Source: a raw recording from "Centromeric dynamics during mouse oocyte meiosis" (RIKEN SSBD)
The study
A collection of confocal time-lapses of mouse oocytes on SUMO, PIAS ligases, Sgo2 and PP2A at centromeres, and on centromeric cohesion.

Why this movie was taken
It is one of several recordings of oocytes expressing mNeonGreen-PIAS(dn)-Rec8f(nc)-CENP-C, a dominant-negative PIAS tethered to kinetochores through a Rec8 fragment that is, by its name, non-cleavable. Other recordings in the set use a fragment that is, by its name, cleavable; the comparison is presumably the purpose, but the record does not say so. Left panel: fluorescence, a maximum projection of 10 planes 2.6 µm apart; green is mNeonGreen on the fusion, magenta is H2B-mCherry (chromosomes). Right panel: transmitted light, middle plane only. Field 30 µm, 0.119 µm per pixel. 147 frames, about 6.02 min apart, 0 to 879 min; the stage at the first frame is not recorded. Depth is lost in the projection. Images are smoothed, gamma 0.8, with one fixed contrast per channel, so a weak channel may show mostly background; bleaching is uncorrected. Three frames are missing and black. Jumps of the whole field are probably stage re-centring. The recording was not selected for what it shows and may be uneventful.
Question the movie was meant to answer (inferred): how do the chromosomes and the green fusion signal behave over time in an oocyte expressing this tethered construct?

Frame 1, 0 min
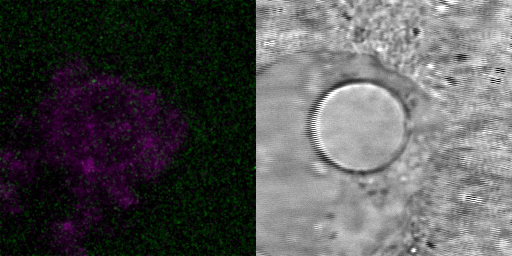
The system is a mouse oocyte, and a 15-hour recording is long enough to cover much of its maturation. Normally the oocyte leaves prophase arrest, breaks down its nucleus and condenses its homologues into bivalents on a spindle. At anaphase I separase cleaves Rec8 cohesin along the arms, while Sgo2-PP2A protects centromeric Rec8 so that sister chromatids stay paired until meiosis II. Here CENP-C should carry a dominant-negative PIAS to kinetochores, probably disturbing SUMOylation there. The Rec8 linker, if truly non-cleavable, should keep PIAS attached after separase acts, whereas a cleavable one would presumably release it.

At the start the oocyte is still in prophase arrest, or only just leaving it. A large granule-free zone with a curved edge is the intact germinal vesicle, and the smooth sphere about 11 µm wide inside it is most likely the nucleolus. H2B-mCherry marks no condensed bivalents: weak, dispersed chromatin overlies and surrounds the sphere, with a few denser patches, and part of the nucleus lies outside the field. The mNeonGreen fusion marks no kinetochores. Its faint haze is about half as strong over the nucleus as in the cytoplasm, which suggests that the fusion is already made but kept out of the nucleus, although cytoplasmic autofluorescence would look similar.

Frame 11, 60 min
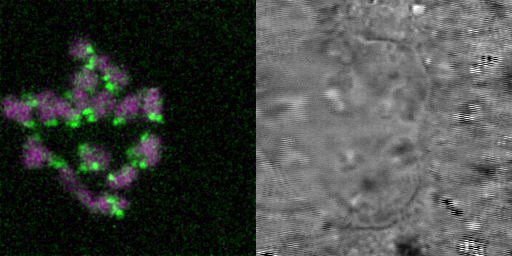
The oocyte resumed meiosis, leaving prophase arrest and entering prometaphase I. H2B-mCherry formed a clear thin shell around the nucleolus by 12-18 min; the nucleolus shrank to a small remnant at 24 min and was gone by 30 min as the chromatin compacted. The nuclear envelope lost its barrier between 18 and 24 min: until 18 min the mNeonGreen haze stayed low over the nucleus, and by 24 min it had nearly evened out with the cytoplasm. Rising Cdk1 activity most likely drove both changes.

Fusion foci appeared on chromatin by 30 min and were bright by 36 min, one or two frames after the barrier fell. A fusion already waiting in the cytoplasm therefore probably reached the centromeres at breakdown, though kinetochore maturation could also have favoured binding. Weaker fusion signal also covers the chromosome arms, so targeting is strongest at centromeres but not exclusive to them. The frames do not show what the tethered PIAS does.

Chromatin then resolved into thick bodies, probably bivalents. By 60 min they surround a cleared centre, with many kinetochores facing it. In normal oocytes, chromosomes gather around a central microtubule mass at this stage; a similar unlabelled spindle could be pushing them outward here.

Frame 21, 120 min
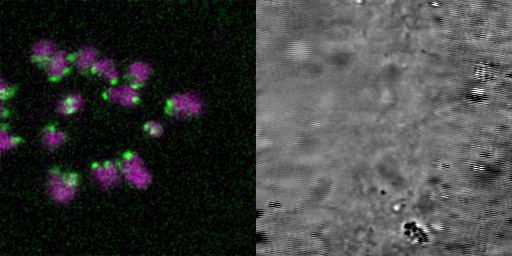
The oocyte remains in prometaphase I, and its bivalents are condensing and spreading apart rather than congressing to a plate. Crowded, touching chromatin at 60 min becomes mostly separate, compact bodies by 120 min. One very elongated body, with fusion foci at both ends, keeps its thin stretch until about 102 min, bends into a U with both foci facing inward by 114 min and is compact by 120 min. Continued compaction or relaxed pulling could explain that, as could two overlapping chromosomes separating.

Many kinetochores still face the cleared centre, with chromosome arms outward. That resembles the prometaphase belt of normal mouse oocytes, where microtubules and chromokinesins push arms outward, and supports the earlier idea of a central spindle, though no microtubules are labelled. The curved boundary around the nuclear area fades by about 90 min, probably as envelope remnants disperse, though a focus change could contribute.

The centromeric foci stay very bright, but the fusion on the chromosomes as a whole has started to fall. Signal along the arms halves between 60 and 120 min, and the total drops by about a third relative to H2B, so weakly bound fusion is probably leaving first. No homologues segregate, so separase-dependent release remains untested; some bivalents lie at or beyond the field edge, preventing a full count.

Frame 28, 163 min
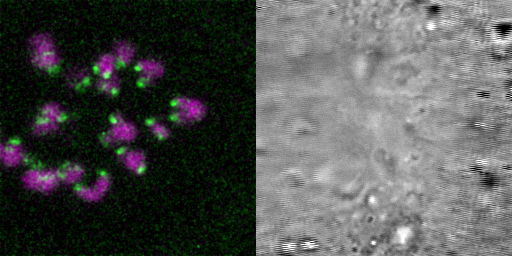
The oocyte is still in prometaphase I: its bivalents keep changing places around the cleared centre, with no metaphase plate and no homologue segregation. Such jostling fits kinetochores repeatedly gaining, losing and correcting microtubule attachments, a process that lasts hours in normal mouse oocytes, so this is not yet evidence of a delay caused by the tethered PIAS.

Many centromeres still face inward. One bivalent bends into a U by 151-163 min, its fusion foci at the inward tips and its chromatin bowed outward, as if spindle forces hold both centromeres while the arms are pushed away. A small bivalent shows foci at opposite ends at 144 and 163 min, perhaps transient bi-orientation. The compact remnant of the earlier elongated body parts into two bodies at 132-138 min, each with its own inward-facing foci, so two overlapping bivalents are the more plausible explanation for its length. Two other neighbours merge into one long body by 144 min and part by 163 min in the same way.

Foci with little chromatin appear in the centre at 126-151 min, probably a bivalent at the edge of the imaged depth rather than detached fusion. Elsewhere the fusion stays bright at centromeres.

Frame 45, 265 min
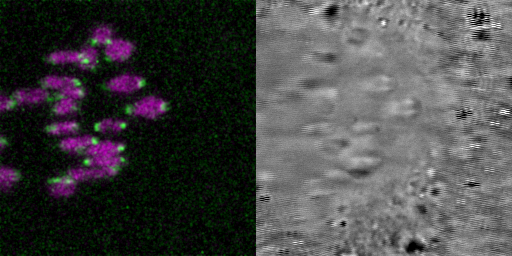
The oocyte is building a bipolar arrangement: its bivalents turn from the inward-facing belt onto one shared axis, and many become bi-oriented. By 199-217 min several carry fusion foci at opposite ends, and by 229 min most lie roughly parallel. Homologous kinetochores are probably now pulled toward opposite poles while chiasmata and arm cohesion resist, which would explain the elongated bodies with centromeres at their tips. This begins about three hours after nuclear breakdown, close to when normal mouse oocytes establish bipolar attachment, so tethered PIAS causes no obvious delay so far.

Congression follows but is incomplete. Bivalents form two loose groups at 217 min and are more crowded by 265 min, yet some remain offset along the axis and a few at the margin still point both foci inward, so correction of attachments probably continues.

No homologues separate, so separase-dependent release is still untested. The fusion remains at centromeres, but its total on the chromosomes falls by about a quarter from 169 to 265 min while H2B does not, so gradual loss or bleaching continues before any separase activity is expected.

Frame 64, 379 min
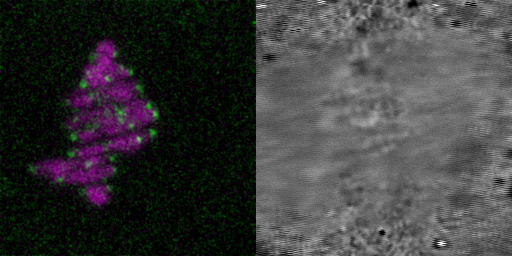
The oocyte is congressing its bivalents, turning two loose groups into a single, still uneven metaphase I-like plate. They remain spread through 301 min, draw together by 325-343 min, and by 379 min form a compact mass. Kinetochores on opposite sides are probably pulling homologues toward opposite poles while chiasmata and arm cohesion hold them together: many bodies are elongated along the shared axis, with fusion foci at their outer tips. A fine streaked texture along that axis, in a granule-poor zone, supports the inferred spindle.

One compact bivalent lags on one side at 325-343 min, its visible fusion focus facing the others, and apparently joins them by 361 min. Another group still projects toward one side at 379 min, so alignment is incomplete.

The fusion stays centromeric but is fading. Its brightest foci lose close to half their intensity between 265 and 379 min, and the decline was under way while the bivalents were still well apart, so overlap in the plate does not explain it. The cytoplasmic haze holds steady, so the whole pool is not visibly bleaching; bleaching of a slowly exchanging bound pool or weaker binding could account for the loss. Separase cleavage is an unlikely cause, because no homologues have separated. Nearly six hours after nuclear breakdown, this is not yet a clear delay.

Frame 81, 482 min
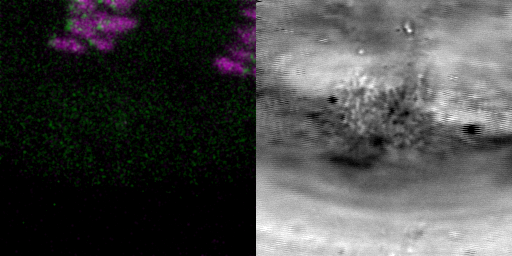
The oocyte has entered anaphase I: its homologues begin to part at about 476 min and are separated by 482 min. Before that, bivalents at the margins kept correcting their positions. One projected poleward at 415-433 min and was drawn back by 446-464 min, giving a more orderly plate of parallel bivalents with many fusion foci at their tips. At 470 min the plate was still about 9 µm deep along the spindle; at 476 min it had lengthened to nearly 13 µm, with foci leading at both ends.

By 482 min two chromatin groups lie on the former spindle axis with a clear gap of about 9 µm between their facing edges. The spindle checkpoint was presumably satisfied, letting APC/C activate separase and remove arm cohesin. This comes about 7.5 hours after nuclear breakdown, within the usual mouse range, so tethered PIAS causes no evident delay or block of anaphase I.

The centromeric fusion stopped fading from about 385 min and was level up to anaphase. Foci remain on the separated chromosomes, as a non-cleavable linker predicts, although centromeric protection could also spare a cleavable one. Both groups are cut off by a field jump that now includes the oocyte's edge, so sister pairing, missegregation and total fusion retention cannot be judged.

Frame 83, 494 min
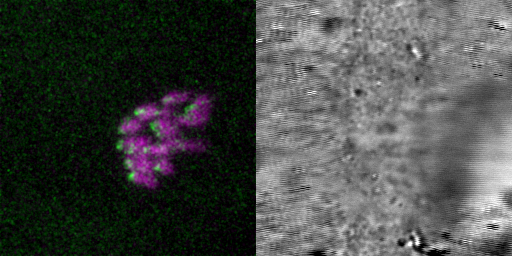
The oocyte is in late anaphase I: one homologue set has moved poleward and stays together as a single group about 11 µm across. Re-centring brings this set fully into view. Many fusion foci lie on its poleward side while chromatin extends toward the former midzone, as expected if kinetochore microtubules pull centromeres first and arms trail. The group becomes more rounded, its poleward side bulging outward by 494 min; one thin arm still trails back, but no chromosome is seen stranded in the visible midzone. The sister set is now out of view, so equal segregation cannot be checked.

The fusion is not merely retained: by 494 min its signal per unit of chromatin is about twice that of the metaphase I plate, and the brightest foci have gained more than a third. This follows a real decline before anaphase, so centromeres are probably taking up fusion again, perhaps because Cdk1 activity drops; a shallower position could contribute. Retention fits an uncleaved linker, although Sgo2-PP2A protection remains an alternative. Sister pairing is not resolved. A smooth zone beyond the trailing arms may be the cortex or a forming furrow, but no polar body is identifiable.

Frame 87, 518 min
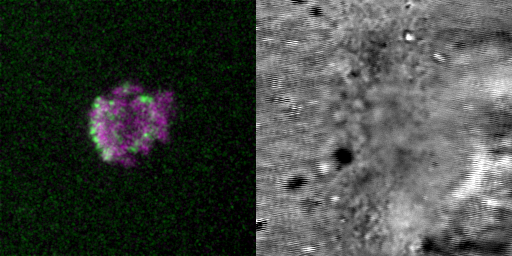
The oocyte is finishing anaphase I: the visible chromosome set is gathering its stragglers into one compact, rounded mass. One small chromatin body on the former midzone side carries its own fusion foci and is separated from the rest by a gap at 500-506 min. It closes on the group by 512 min and is nearly absorbed by 518 min. It was therefore probably a chromosome delayed in its poleward movement, rather than just a trailing arm, and not left behind.

The fusion foci, earlier concentrated poleward, now also outline much of the mass, with diffuse chromatin inside. Loosening of the anaphase arrangement as a meiosis II spindle begins to form could explain this, as could tilting of the set. The fusion keeps increasing, reaching about three times its metaphase I level per unit of chromatin by 518 min. That argues against wholesale release by separase within the first 40 minutes, but newly bound fusion could mask a loss, and sister pairing is unresolved.

Beyond the midzone side, a curved boundary sharpens from 506 min. It probably marks cortex reshaping during polar body extrusion, which would make this the egg's set, though field movement and focus could contribute.

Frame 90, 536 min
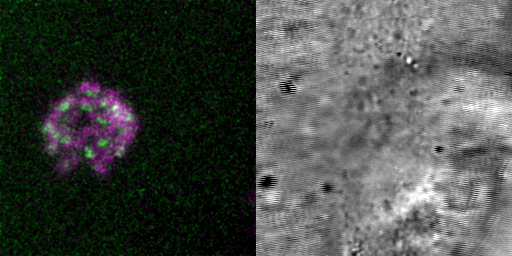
The oocyte is probably passing from anaphase I through a brief interkinesis toward prometaphase II: its retained chromosome set stops compacting and opens into a looser ring. The straggler merges into the outline by 524 min. By 530 min individual bodies separate and gaps open inside the set, and by 536 min chromatin surrounds a partly cleared centre, about 11 µm across, with two bodies projecting outward. Many fusion foci now lie inside the chromatin outline, and the poleward bias is lost. This resembles the earlier meiosis I belt, so a new spindle may be pushing arms outward. In other mouse oocytes, however, no such ring was seen in prometaphase II (PMC6680117), so tilting toward an end-on view could contribute. The chromatin forms no nucleus with dispersed chromatin; other mouse oocytes decondense it only partly, about 40 minutes after anaphase onset, before chromosomes individualise again (PMC6680117).

The fusion is at its post-anaphase peak at 518-530 min, about three times its metaphase I level per unit of chromatin. Some foci form close pairs, possibly cohered sister centromeres, but chromatids cannot be counted.

Faint H2B signal at the field edge, about 20 µm away on the former midzone side, may be the other set and would support polar body extrusion.

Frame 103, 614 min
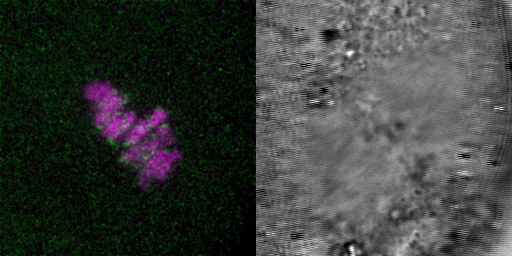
The oocyte has extruded its first polar body and is building a metaphase II-like plate. At 560 min a granular compartment beyond a curved boundary holds separate H2B bodies, which supports the earlier identification of the faint edge signal as the other homologue set.

The egg's chromosomes spread from their ring into scattered bodies by 560 min, then congress quickly: an irregular arc at 578 min becomes a band about 14 µm long by 602-614 min. The plate forms a little over two hours after anaphase onset, close to the two and a half hours seen in other mouse oocytes (PMC6680117). Fine streaks run across the band through a granule-poor zone, suggesting a bipolar meiosis II spindle. Alignment implies that many sister centromeres remain paired and can be pulled both ways, although single chromatids cannot be excluded.

The fusion loses its post-anaphase gain: signal per unit of chromatin falls by more than half between 530 and 554 min, back to about the metaphase I level, and then stays nearly flat to 614 min while H2B stays bright. Separase should have acted earlier, and the fall coincides with chromosomes individualising for meiosis II, so weaker CENP-C binding as Cdk1 activity returns is a plausible guess; turnover or depth remain possible. Fusion still bound at the metaphase I level fits retention through anaphase I.

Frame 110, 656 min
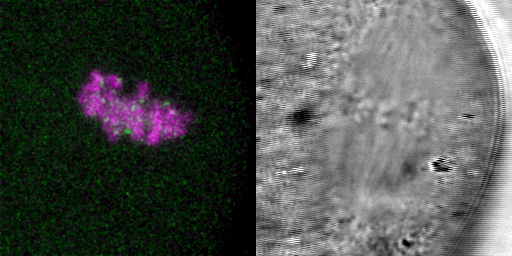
The oocyte is holding a metaphase II-like arrangement, but its plate is still correcting alignment. A small chromatin body sits 6-7 µm off the plate midline toward one pole at 626-632 min, is closer, about 3.5 µm, at 638 min, lies about 8 µm out at 644 min, and by 656 min has probably returned as a projection on the same side. If this is one body throughout, it is being pulled both ways. At 638 min a bright fusion focus caps its poleward tip, just before it moves outward by almost 5 µm in one frame, as if the centromere led; at 644-650 min the focus is on its plateward side. A prematurely separated chromatid, lacking a sister to balance poleward pull, could behave this way, and weakened centromeric cohesion is one possible effect of tethered PIAS. A small chromosome with its sisters still paired fits too, because sister foci are unresolved.

Streaks now cross the plate within a clear granule-poor zone, supporting a bipolar spindle. Its inferred axis turns toward the line of the nearby cortex, as in normal mouse eggs, although rotation of the whole oocyte could contribute.

The fusion stays weak but detectable at centromeres, so its earlier dimming was not complete loss. No coordinated sister separation occurs.

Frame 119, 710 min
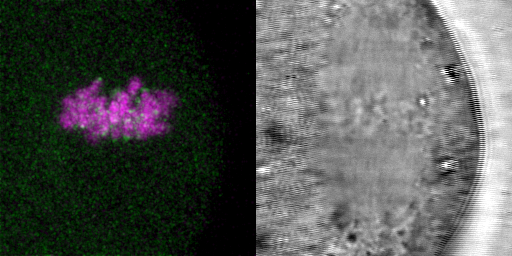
The oocyte remains in a metaphase II-like state, and its plate becomes more orderly after another poleward excursion. At 674 min a round chromatin body about 2 µm wide lies roughly 7 µm from the plate midline, on the same side as earlier excursions, while other chromatin projects from both faces. At 680 min a body on that side is only about 4.5 µm out, and by 686 min none is separate and the chromosomes form a compact band, kept through 710 min with only short projections. This stepwise approach makes a return to the plate more likely than loss from the imaged depth. Repeated excursions would suit a single chromatid with unbalanced attachments, but a return also fits a paired chromosome correcting its attachments; no fusion focus is clear on it.

The streaked, granule-poor spindle zone stays roughly parallel to the cortex. Without coordinated sister separation, this fits the usual metaphase II arrest, in which Emi2 restrains APC/C. Weak fusion foci persist without clear further loss.

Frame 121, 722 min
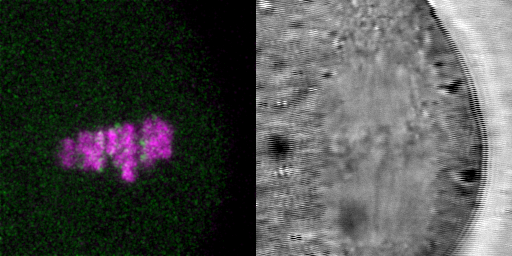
The oocyte remains in a metaphase II-like state, but its plate is still correcting alignment, so the order seen at 686-710 min was not final. At 716 min a chromatin body about 2 µm long stands clear of one face, while another projects from the opposite face. By 722 min the first is no longer separate and has probably rejoined the plate; a single blunt projection remains opposite.

A weak fusion focus lies near the plateward end of the first body. Mouse chromosomes are telocentric, so its centromere may have been pulled toward the plate with the arm trailing poleward. That fits a returning chromosome, but does not show whether it has one chromatid or two.

By 722 min gaps divide the plate into columns roughly parallel to the spindle streaks, probably chromosomes seen more edge-on as the spindle tilts. Sisters do not separate in a coordinated way, consistent with continued arrest, and weak fusion foci persist.

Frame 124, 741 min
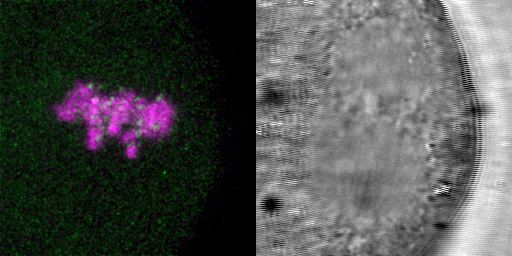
The oocyte still holds a metaphase II-like state, but its plate has become less orderly, with chromosomes now leaving both faces. It broadens and its columns blur at 728 min. By 735 min two bodies project toward one pole, each with a fusion focus at or near its outer tip. In telocentric mouse chromosomes, this suggests kinetochore microtubules were pulling these centromeres poleward. Neither stands out by 741 min, when two or three projections extend from the opposite face instead, one ending in a small knob on a narrow neck. Fusion foci lie nearer the plate than these tips, so here arms may be pointing poleward.

Excursions toward both poles suggest unstable or unbalanced attachments at several chromosomes, more than the single wanderer considered earlier. Weakened centromeric cohesion could produce this, but so could attachment correction between paired sisters, and spindle tilt may exaggerate it. No coordinated sister separation occurs, so arrest probably continues; weak fusion foci persist without clear further loss.

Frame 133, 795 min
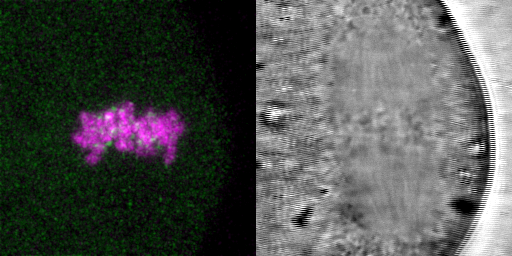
The oocyte remains in a metaphase II-like state: its plate spreads out, then narrows again without the coordinated sister separation of anaphase II. By 747 min the chromosomes cover about 12 µm in both directions, with bodies standing out on both faces. Several fusion foci lie toward the middle, at the inner ends of outward-pointing chromatin, so these centromeres are not leading a move to the poles. Arms could be pushed outward while attachments are corrected. However, spindle streaks are faint during this spread and clear once the band is compact, so tilt toward an end-on view probably explains part of it, and part of the two-sided disorder at 741 min.

Two excursions on one face are more convincing. At 765 min one chromatin body stands free nearly 6 µm from the midline while a second projects beside it. By 771 min only a projection from the plate remains near the first position, and another body lies free toward the cortical end, still about 5 µm out at 783 min. None is separate by 789 min, so they rejoined or left the imaged depth. Neither carries a strong focus, so single chromatids and paired chromosomes both remain possible, but more than one chromosome is now involved. Weak foci persist elsewhere, and two short projections remain on the opposite face at 795 min.

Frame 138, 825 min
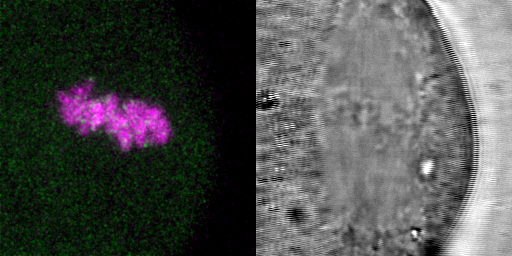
The oocyte remains in a metaphase II-like state, but its plate has become oblique and another chromosome has made a poleward excursion. By 801 min the plate is divided into two blocks offset along the spindle axis, and by 825 min they form a slanted band about 13 µm long, while the faint spindle streaks still run roughly parallel to the cortex. Groups of chromosomes have probably shifted toward opposite poles without leaving the plate, as if forces on them are unevenly balanced; spindle tilt in the projection could add to this.

One chromatin body stands out about 5 µm from the plate midline at 807 min and no longer projects separately by 825 min. A weak fusion focus at its outer tip at 807 and 819 min suggests a centromere pulled poleward, but a brighter focus near its plateward end at 819 min leaves its orientation, and whether it is one chromatid or a pair, unresolved. Sisters do not separate en masse, so arrest probably continues, with weak fusion still at centromeres.

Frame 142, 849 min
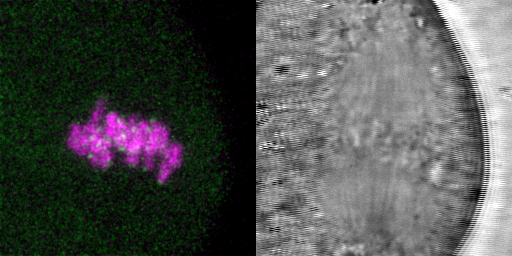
The oocyte remains in a metaphase II-like state, but a chromosome or chromatid now lies much farther from the plate than in any earlier excursion. At 831 min a chromatin body about 3 µm long lies roughly 10 µm from the plate midline, approaching the inferred spindle pole; it is about 11 µm away at 837 min and gone by 843 min. A clear fusion focus caps its outer tip at 831 min, suggesting a centromere held poleward, as expected for a single chromatid or a paired chromosome attached mainly to one pole. It was absent at 825 min, so it either moved over 1 µm per minute or entered and left the imaged depth, which means some earlier disappearances need not have been returns. In other mouse eggs, centromeres at metaphase II stay within about 2 µm of the equator and hold stable attachments (PMC6680117), so this is well outside normal behaviour.

On the opposite face, a body at the cortical end of the plate carries a bright fusion focus on its outer edge at 837 min, stands nearly detached at 843 min and lies against the plate end by 849 min. Weakened centromeric cohesion becomes more plausible but remains unproven. Most chromosomes stay at the plate, without anaphase II.

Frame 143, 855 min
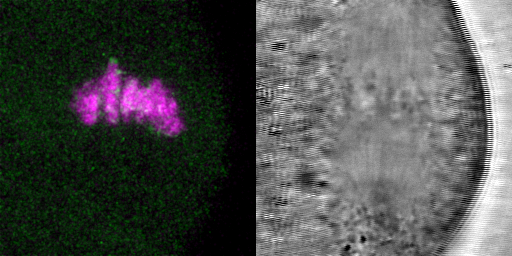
The oocyte remains in a metaphase II-like state, with one chromosome or chromatid at the plate now probably being pulled poleward by its centromere. A thin chromatin projection already left this face at 849 min without a clear focus. By 855 min its tip, roughly 5 µm from the plate midline, carries fusion signal that looks like two foci about 0.5 µm apart. If real, the pair could be cohered sister centromeres facing the same pole, an attachment error that needs no loss of cohesion. Two overlapping chromatids or noise could look similar, so this only slightly weakens the case for a lone chromatid here.

At the cortical end, the body that pointed toward the opposite pole at 849 min no longer hangs clear and forms a blunt plate end, probably drawn back. Gaps again divide the plate into columns along the spindle axis, but its length stays near 13 µm and sisters do not separate en masse. Other fusion foci look fainter, which one frame cannot distinguish from a change in depth.

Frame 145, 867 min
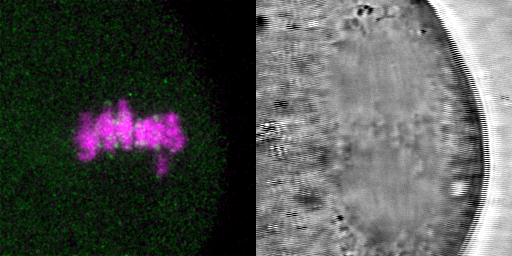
The oocyte remains in a metaphase II-like state: its plate is straightening while chromosome excursions switch from one face to the other. The projection that carried paired foci at 855 min is probably being drawn back. Two neighbouring projections stand on that face at 861 min, the taller still about 5 µm from the midline, and the tallest reaches only about 4 µm by 867 min. No paired focus is clear at either tip, so the idea of cohered sisters there gains no support.

On the opposite face, a thin chromatin body extends about 5 µm from the midline near the cortical end by 867 min. A fusion focus lies at that spot at 861 min, suggesting its centromere may have led. By 867 min, however, weak signal lies nearer its base and none is clear at its tip, so an arm pushed outward is equally possible.

Fusion foci are clearer again along the plate, so their faintness at 855 min was probably depth or noise. The plate stays about 13 µm long, with faint spindle streaks on both sides and no anaphase II.

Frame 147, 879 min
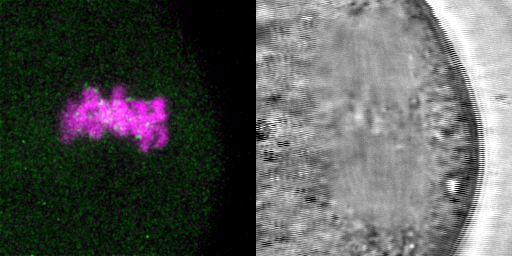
The oocyte ends the recording in a metaphase II-like state, still moving chromosomes back and forth without separating sisters en masse. The chromatin body near the cortical end stays out at 873 min, its tip over 4 µm from the plate midline. By 879 min it no longer hangs separately; two short, blunt projections occupy that area, so it was probably drawn back. At 873 min a weak fusion focus marks its tip and a brighter one lies near its base. The latter may belong to a neighbour, so the centromere's position remains unresolved.

On the opposite face, a fusion focus caps a thin projection at 873 min, as if its centromere leads poleward; by 879 min two broader projections stand there.

More than four hours after the plate formed, weak centromeric fusion persists and most chromosomes remain aligned, consistent with metaphase II arrest. In other mouse eggs, attachments made by the end of prometaphase II are stable and even faulty ones are kept (PMC6680117), so hours of repeated excursions are not simply normal correction. They fit weakened centromeric cohesion better, but unstable attachment of paired sisters remains possible. This recording alone cannot establish an effect of tethered PIAS, or that non-cleavage explains the fusion's persistence.

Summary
The oocyte completed meiosis I and reached a metaphase II-like state. It began with an intact nucleus and a large nucleolus; the envelope barrier fell at 18-24 min and the nucleolus was gone by 30 min. The CENP-C-targeted fusion marked centromeres from 30-36 min. Condensing bivalents formed a belt with kinetochores facing inward (60-163 min), then bi-oriented from 199-265 min, probably because poleward pull was resisted by chiasmata and arm cohesion. An uneven plate formed by 379 min.

Homologues began to part at about 476 min and were separated by 482 min, about 7.5 hours after nuclear breakdown. Separase presumably cleaved arm cohesin. One straggler rejoined the visible set by 518-524 min. The chromosomes stayed compact, opened into a ring at 536 min, and formed a second plate by 602-614 min, with polar body extrusion supported at 560 min. From 626 to 879 min chromosomes repeatedly left the plate, but sisters never separated en masse, consistent with metaphase II arrest.

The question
The movie answers this partly. The chromosomes resume meiosis, congress, pass anaphase I without evident delay and form a second plate (0, 379, 482 and 614 min). The fusion loads onto centromeres at nuclear breakdown, fades through prometaphase I to a low, level signal by about 385 min, rises about three-fold per unit of chromatin after anaphase I (peak 518-530 min), then falls back to about its metaphase I level by 554 min and persists weakly to 879 min. No net loss across anaphase I fits a non-cleavable linker. In two other non-cleavable recordings the metaphase II signal also stays near or above its metaphase I level, while in three cleavable ones it ends lower, to differing degrees. Sister pairing is unresolved, so the effect on cohesion remains open without chromatid counts and a control lacking dominant-negative PIAS.

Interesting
1. Fusion at centromeres rises after anaphase I and falls as meiosis II begins (494-554 min), without a matching change in H2B. The same rise appears in the other recordings, cleavable ones included, so it probably reflects the cell cycle, perhaps CENP-C binding better while Cdk1 is low, rather than the linker. The rise is clear, its cause is not: depth may add to it. Photobleaching recovery and a co-imaged CENP-C reference would help.

2. Chromosomes make repeated excursions from the metaphase II plate, one reaching about 11 µm (831-837 min), whereas centromeres in normal eggs stay within about 2 µm of the equator (PMC6680117). Detached bodies recur in the two other non-cleavable recordings and are absent from the settled plates of three cleavable ones, although end-on views could hide some there. This supports an effect of keeping dominant-negative PIAS at centromeres after anaphase I, probably weakened cohesion. Detached bodies hold about 3-4% of the set's H2B, between an average chromatid (2.5%) and a sister pair (5%), so lost cohesion is not shown. Chromosome spreads with centromere counts would distinguish these.

3. The fusion appears at centromeres only at nuclear breakdown (30-36 min). Until 18 min its haze is low over the nucleus, and it nearly evens out by 24 min, so it is probably made early but kept out of the nucleus, and would inhibit PIAS at centromeres only after meiosis resumes. I am fairly sure of the timing; some of the haze could be autofluorescence. Imaging oocytes held in prophase arrest, with or without an added nuclear-import signal, would test this.

